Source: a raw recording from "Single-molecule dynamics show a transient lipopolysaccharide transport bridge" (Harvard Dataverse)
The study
LPS is carried from the inner to the outer membrane by the Lpt proteins. The authors image bacteria (inferred to be live Escherichia coli) with one subunit, LptA, B, C, D or E, dye-labelled: fast recordings for tracking, slower ones for spot lifetimes. Other recordings involve arabinose-induced LptC variants or LpxC inhibition.

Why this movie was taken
It is one of several lifetime recordings of LptA, the periplasmic subunit, in untreated cells; LptC and LptB were also filmed. Grey is labelled LptA (tag and dye unknown). TIRF lights only the side of each cell next to the coverslip; cell outlines are not shown. No stimulus is recorded. Single panel, 150 frames 0.50 s apart, 0 to 74.8 s, the start of a 200 s recording. The view is a spot-rich 30.7 µm square, enlarged to 0.080 µm per pixel, lightly smoothed, background-subtracted, at fixed contrast; no bleach or drift correction. Spots are diffraction-limited; they can also vanish by bleaching, blinking or leaving the lit zone, and some may be dye stuck to the glass.

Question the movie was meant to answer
How long does each LptA spot stay detectable, and how do its position and brightness behave meanwhile?

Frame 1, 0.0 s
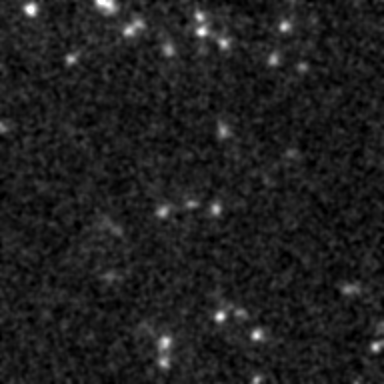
LptA is the periplasmic link in the machine that carries LPS to the surface of Gram-negative bacteria. In work on E. coli, the ATPase LptB, with LptF and LptG, extracts LPS from the inner membrane and pushes it through LptC and along the matching folds of LptA to LptD/LptE in the outer membrane. A bridge needs LptC, LptA and LptD joined end to end. An LptA in a bridge is tethered at both membranes and should barely move, whereas a free one should diffuse through the periplasm fast enough to blur in slow recordings. The movie therefore asks how long individual LptA molecules stay put, a possible readout of bridge lifetime if bleaching can be separated from release.

At the start, labelled LptA is sparse, with roughly two dozen resolvable spots. Many are compact and bright, as expected of molecules held still during the exposure and probably bridged, although dye stuck to the glass would look the same. Some lie only 1 to 2 µm apart, close enough to share one cell. Fainter, elongated patches near the sharp spots may be mobile LptA smeared by diffusion, or molecules deeper in the lit zone. Brightness varies several-fold, so some spots may contain more than one dye. One frame cannot yet show persistence.

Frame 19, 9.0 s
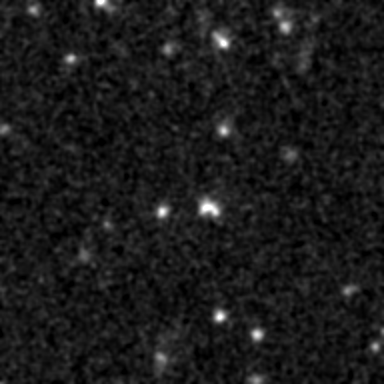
LptA now separates into two behaviours: some molecules hold one position for the whole 9 s, while others shift or smear within a second or two. At least half a dozen compact spots, including the isolated pair in the lower part of the field and several in the upper part, stay put, as tethering in a bridge would predict, although glass-stuck dye remains possible. The neighbouring pair near the bottom instead rearranges repeatedly and ends as a faint smear, suggesting LptA that is mobile or only briefly held.

Several spots disappear at different times: of two touching spots near the top, one is lost by 1 s and the other only between 6 and 7 s. Bleaching and release look alike here. The spot in the upper corner vanishes by 1 s, is back at the same place at 6 s, then sits about 0.3 µm away from 7.5 s. Disappearance therefore need not mean disassembly: it may have blinked, but the shift leaves rebinding or a second molecule possible. In mid-field, a place that is empty at 2.0 and 3.5 s becomes bright by 7 s, after faint signal has flickered around it. By 9 s the signal forms a short arc, probably molecules arriving close together or one moving during exposure.

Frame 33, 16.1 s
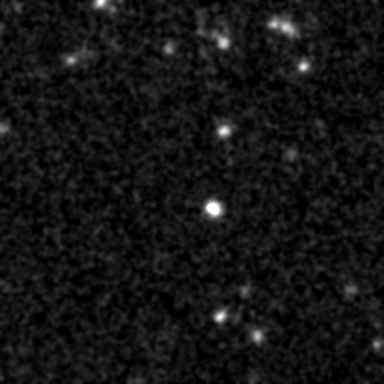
LptA appears to switch between mobile and held states. At the upper right, one site carries a faint spot from the start and a diffuse streak crosses it at 9 to 10 s. Between 13.1 and 13.6 s it brightens in one step to a sharp spot, which stays put through 16.1 s. This is what capture of an extra LptA into a bridge would look like, although unblinking there could do the same. Another LptA first shows at about 12 s, roughly 3 µm from the held lower pair, and then dims without leaving its site.

The lower mobile LptA shows the reverse: it shifts about 1.5 µm, sharpens between 11 and 12.6 s, smears and drifts back, and is gone by 16.1 s. That excursion fits within one cell and suggests brief holding at most.

The compact spot left of the mid-field arc holds its site, then disappears between 12.6 and 13.6 s without visibly moving away, so bleaching or rapid release are both possible. The arc itself condenses into one bright, round spot, probably several dyes within the diffraction limit. The lower pair and several upper spots have now persisted for 16 s, lengthening the minimum dwell if they are in cells.

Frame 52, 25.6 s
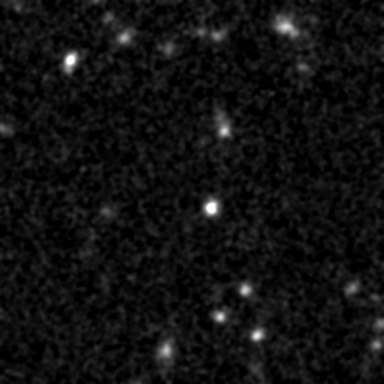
A roaming LptA appears to be caught in the upper left. At 24.6 s faint spots lie along a line of about 3.5 µm, roughly a cell length, ending at a dim spot that has kept its place since 0 s. Half a second later that site is about twice as bright, and it stays sharp and still through 25.6 s. Diffusion along one periplasm followed by capture would explain this, though another molecule could have arrived or unblinked there.

Other LptA stays held. The lower pair keeps its sites, now for at least 25.6 s, and the third LptA, about 3 µm away, is faint at 16.1 s but sharp from 22.6 s without moving. Capture into a bridge, a second dye or a change in illumination depth could each explain that brightening.

The apparent capture in the upper right lasted about 7 s. It is lost abruptly between 20.1 and 20.6 s, leaving the same faint signal that was there before the molecule arrived. An abrupt loss fits release and bleaching equally well.

The lower mobile LptA was not permanently lost: signal is back in its area at 17.6 s, becomes a displaced smear by 22.6 s, then returns by 25.6 s. This suggests confinement within one cell with brief pauses, though molecules could be exchanging. The bright mid-field spot dims, elongates, then rounds up again at nearly the same site, more like several LptA molecules than one tethered molecule.

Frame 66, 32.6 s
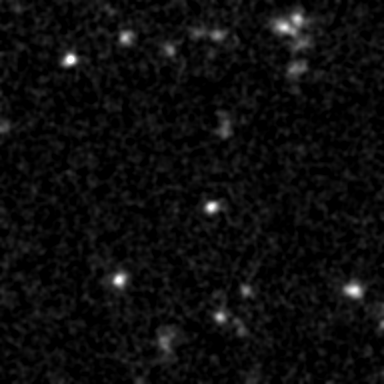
LptA keeps switching between held and mobile states, and the stationary population turns over one molecule at a time. Of the three lower stationary LptA spots, the one nearest the bottom edge drops to a faint trace between 27.1 and 27.6 s. Above mid-field, an isolated LptA held since the start dims between 27.6 and 29.1 s to a weak remnant at the same place. Bleaching or release could explain either loss, and the remnant may be a separate faint, immobile source. The other two lower spots keep their sites, although one brightens by 31.6 s and dims sharply a second later, perhaps from a second dye briefly present. The three lower sites lie about 3 to 4 µm apart, in a triangle too wide for one typical rod-shaped E. coli, so they probably lie in at least two cells.

The lower mobile LptA smears out, condenses at 30.1 s into two compact spots about 2.6 µm apart, then blurs again. Two molecules in one cell, each pausing briefly, probably explain this better than one.

Between 31.6 and 32.6 s, a bright LptA appears where none was visible, either captured or unblinked. The bright mid-field LptA stays compact throughout.

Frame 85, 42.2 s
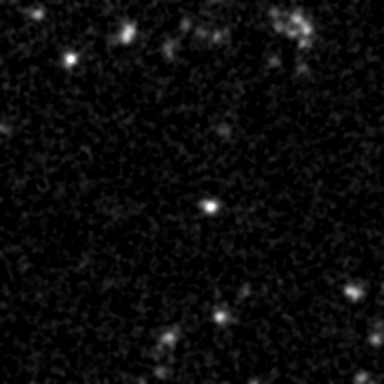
LptA is visiting held sites for a few seconds while a few copies stay much longer. The bright LptA sharp at 32.6 s in the lower left, probably the newcomer noted earlier, fades in place by 34.1 s and is gone by 35.6 s. So this detection was brief, through either early release or bleaching. Another LptA appears by 35.6 s less than 1 µm from the long-lived upper-left one, dims by 37.1 s and is gone by 39.2 s, while its neighbour never moves.

The mid-field signal briefly resolves at 40.7 s into two spots about 1 µm apart, supporting more than one labelled LptA there.

The lower mobile LptA stretches into a streak of roughly 3 to 4 µm at 35.6 s, about one cell length, then condenses into a sharp spot by 40.7 s. This suggests diffusion along the periplasm, then a pause or capture, though molecules may be exchanging.

One lower stationary LptA still holds its site at 42.2 s; its dimmer partner flickers.

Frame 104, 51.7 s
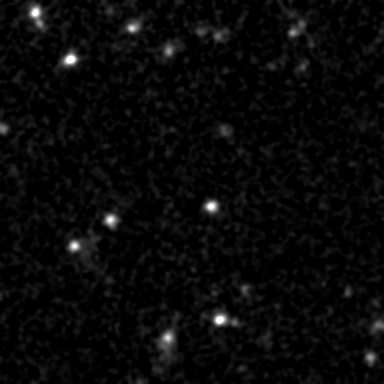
LptA keeps pausing and moving on, and held molecules still appear at places where none was visible. On the left, where no distinct spot was visible at 42.2 s, a faint trace at 47.2 s becomes two spots by 48.7 s. One then holds its site through 51.7 s, as a captured LptA would. The other is missing at 50.2 s and reappears about 1 µm away at 51.7 s, suggesting movement or a second molecule. Diffusion into the lit zone or unblinking could explain both arrivals.

Below mid-field, the LptA held since 0 s dims at 47.2 s and is lost by 47.7 s, leaving only a smear beside its site. When a sharp spot returns at 50.7 s it is soon brighter than before and sits about 0.16 µm from the old position, well beyond the roughly 0.03 µm scatter of either stay. A simple blink of one fixed molecule would return to the same point, so recapture at a neighbouring site, or a different LptA, is more likely.

The compact LptA at lower right drops abruptly to a faint trace between 47.2 and 48.7 s, by bleaching or release. The upper-left and mid-field LptA spots hold their sites throughout, and signal in the lower mobile area now keeps returning to one site. The upper-right patch, probably several LptA molecules, breaks up and dims.

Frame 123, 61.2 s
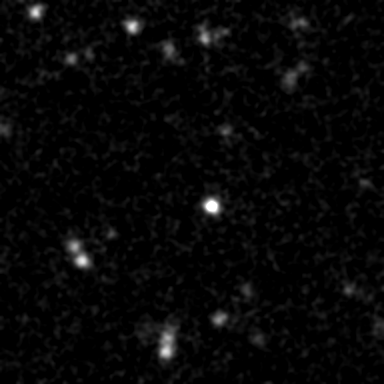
LptA in the left-hand group seems to go from roaming to held. The sharp spot on the upper side of the group leaves its site by 53.2 s, when fainter signal lies between it and its stationary neighbour. By 54.7 s this is a smear against that neighbour, and by 56.2 s a compact spot about 1.3 µm from it, which keeps its site through 61.2 s. Diffusion of one LptA along the periplasm, then capture into a bridge, would explain the sequence, though a second molecule could have taken over.

The mid-field LptA elongates at 53.2 s, then becomes rounder and brighter by 54.7 s and stays so. A second labelled LptA probably settled within the diffraction limit.

The bright upper-left LptA is lost in one step between 56.2 and 56.7 s, after about 31 s at that site. The weaker signal left in place matches what was there before it arrived, so one dye was lost, by bleaching or with the molecule's release, beside a separate faint source. A brighter LptA appears about 1 µm away at 59.7 s and has faded by 61.2 s. The lower stationary LptA weakens from about 57.5 s without moving away, which may be partial loss of a multi-dye spot.

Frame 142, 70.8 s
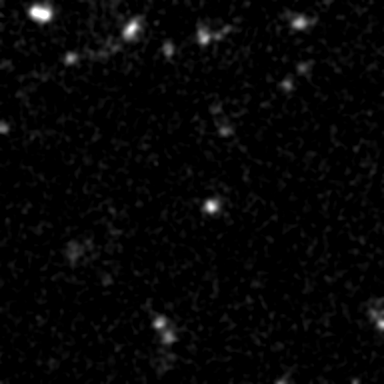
LptA keeps turning over site by site, and the capture described on the left did not last. The newcomer is lost between 63.8 and 64.3 s, after about 8 s at its site. Its older neighbour follows between 64.8 and 65.3 s, after about 16 s. Signal then flickers nearby, sharpens about 1 µm from both former sites by 67.8 s and blurs by 70.8 s. Release, movement and a brief pause would explain this, as would bleaching followed by another molecule.

The lower stationary LptA is gone by about 62.2 s, ending a second stay of some 11 s. The mid-field LptA drops in one step between 62.8 and 63.3 s but keeps its position and its earlier level, as expected if the copy that joined it about 9 s before bleached or left. A faint companion about 1.5 µm away is visible from 67.8 to 68.8 s.

In the upper left, a mobile copy comes and goes beside one held spot from 64.8 s. In the corner, a very bright spot appears at 69.8 s about 0.8 µm from a held LptA and stays there through 70.8 s, touching it. It is bright enough that it may be more than one dye. The upper-right LptA instead condenses by 62.8 s and stays, probably held for at least 8 s.

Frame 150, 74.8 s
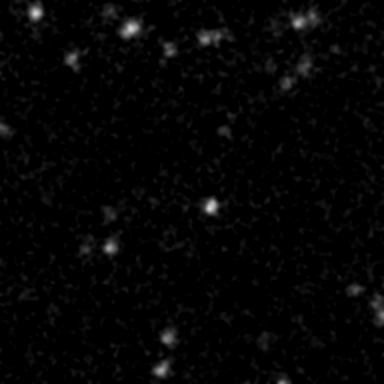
LptA ends this excerpt as it began, with a few copies held while others visit sites for seconds or less. On the left, the diffuse signal at 70.8 s is replaced by 71.3 s with a sharp LptA about 3 µm away, which keeps its site through 74.8 s. Fainter signals flicker around it on several sides. Capture of a mobile molecule is possible, but so is arrival or unblinking of another.

Among the lower LptA, one of two close spots blurs at 72.8 s and is gone by 73.3 s, while its neighbour stays put. Signal farther down smears, then sharpens by 74.8 s. The lost molecule could have moved there, but faint signal was already present, so a second copy is equally likely.

In the upper-left corner, the very bright newcomer is lost between 71.8 and 72.3 s, after only about 2.5 s, while the held LptA it touched remains. The mid-field LptA stays in place; a companion resolved about 1 µm away at 74.3 s is gone 0.5 s later. Sites still occupied give only minimum dwell times, and bleaching remains unseparated from release.

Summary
LptA links the inner- and outer-membrane parts of the LPS transporter. In work on E. coli, LptB2FG extracts LPS and drives it through LptC and LptA to LptD/LptE. LptA in a complete bridge should stay put, whereas free LptA should diffuse and blur.

Both behaviours appear, with no stimulus. The mid-field site is empty at 2.0 and 3.5 s, then occupied from about 6.5 to 74.8 s, probably by several copies. In the upper left, a bright LptA arrives at 25.1 s, just after faint spots line up toward its site, and leaves in one step at 56.2 s. A dim spot is present there before, and a similar one remains afterwards. A lower stationary LptA holds from 0 to 47 s; after a dark gap, a spot holds about 0.16 µm away from 50.7 to 61.7 s. Other copies stay for seconds. The lower mobile LptA smears over 3 to 4 µm at 35.6 s, then sharpens by 40.7 s at a site that stays mostly occupied to the end, probably by diffusing along a cell's periplasm and being held. LptA therefore probably alternates between searching and being held, but bridge assembly itself is not visible.

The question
The movie answers this partly. Detectable stays range from about one frame (the mid-field companion at 74.3 s), through 2 s (the newcomer at 32.6 s), 7 s (upper right, 13.6 to 20.1 s), 8 and 16 s (the left-hand pair) and 31 s (upper left), to at least 47 s at the lower stationary site. The 68 s at mid-field is an occupancy time. Held LptA keeps its position to about 0.03 µm, and often appears or vanishes in one step, as single dyes do. Mobile LptA shifts and blurs. These are not bridge lifetimes, because bleaching, blinking, replacement and the end of the excerpt remain unresolved, and a few faint spots that hardly change for 75 s may be dye on the glass. Among detections lasting over 2 s, roughly a quarter to a third exceed 10 s in three LptA recordings, including this one, against about a tenth in two LptC recordings. This hints that LptA is held longer, if labels and lighting match, although LptC movement would also shorten its detections.

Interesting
LptA signal returns to the same neighbourhoods after dark periods, but not always to the same point. The lower stationary spot comes back 0.16 µm away, and the upper-left corner spot about 0.5 µm away at 40 s. A fixed molecule that blinked should not move, so rebinding at a nearby LptD/LptE or LptB2FGC, or a new copy, is likelier. Confidence is moderate for a different position and low for reused docking sites. Two-colour imaging with LptD or LptC, plus cell outlines, would test this.

The mid-field site seems to hold several LptA molecules, since it splits into two spots at 40.7 s, brightens by 54.7 s, then drops back about 9 s later. Confidence is moderate for several dyes, but low for neighbouring bridges or LptA oligomers, which form in vitro but are not strictly needed for growth [PMC5575297]. Bleaching-step counting and oligomerisation mutants would help.

Brief pauses between smears, as in the lower mobile LptA, may be partial docking to LptC or LptD that fails to complete a bridge. Confidence is low, because molecules may exchange. Faster tracking of LptA mutants unable to bind either partner would test it.

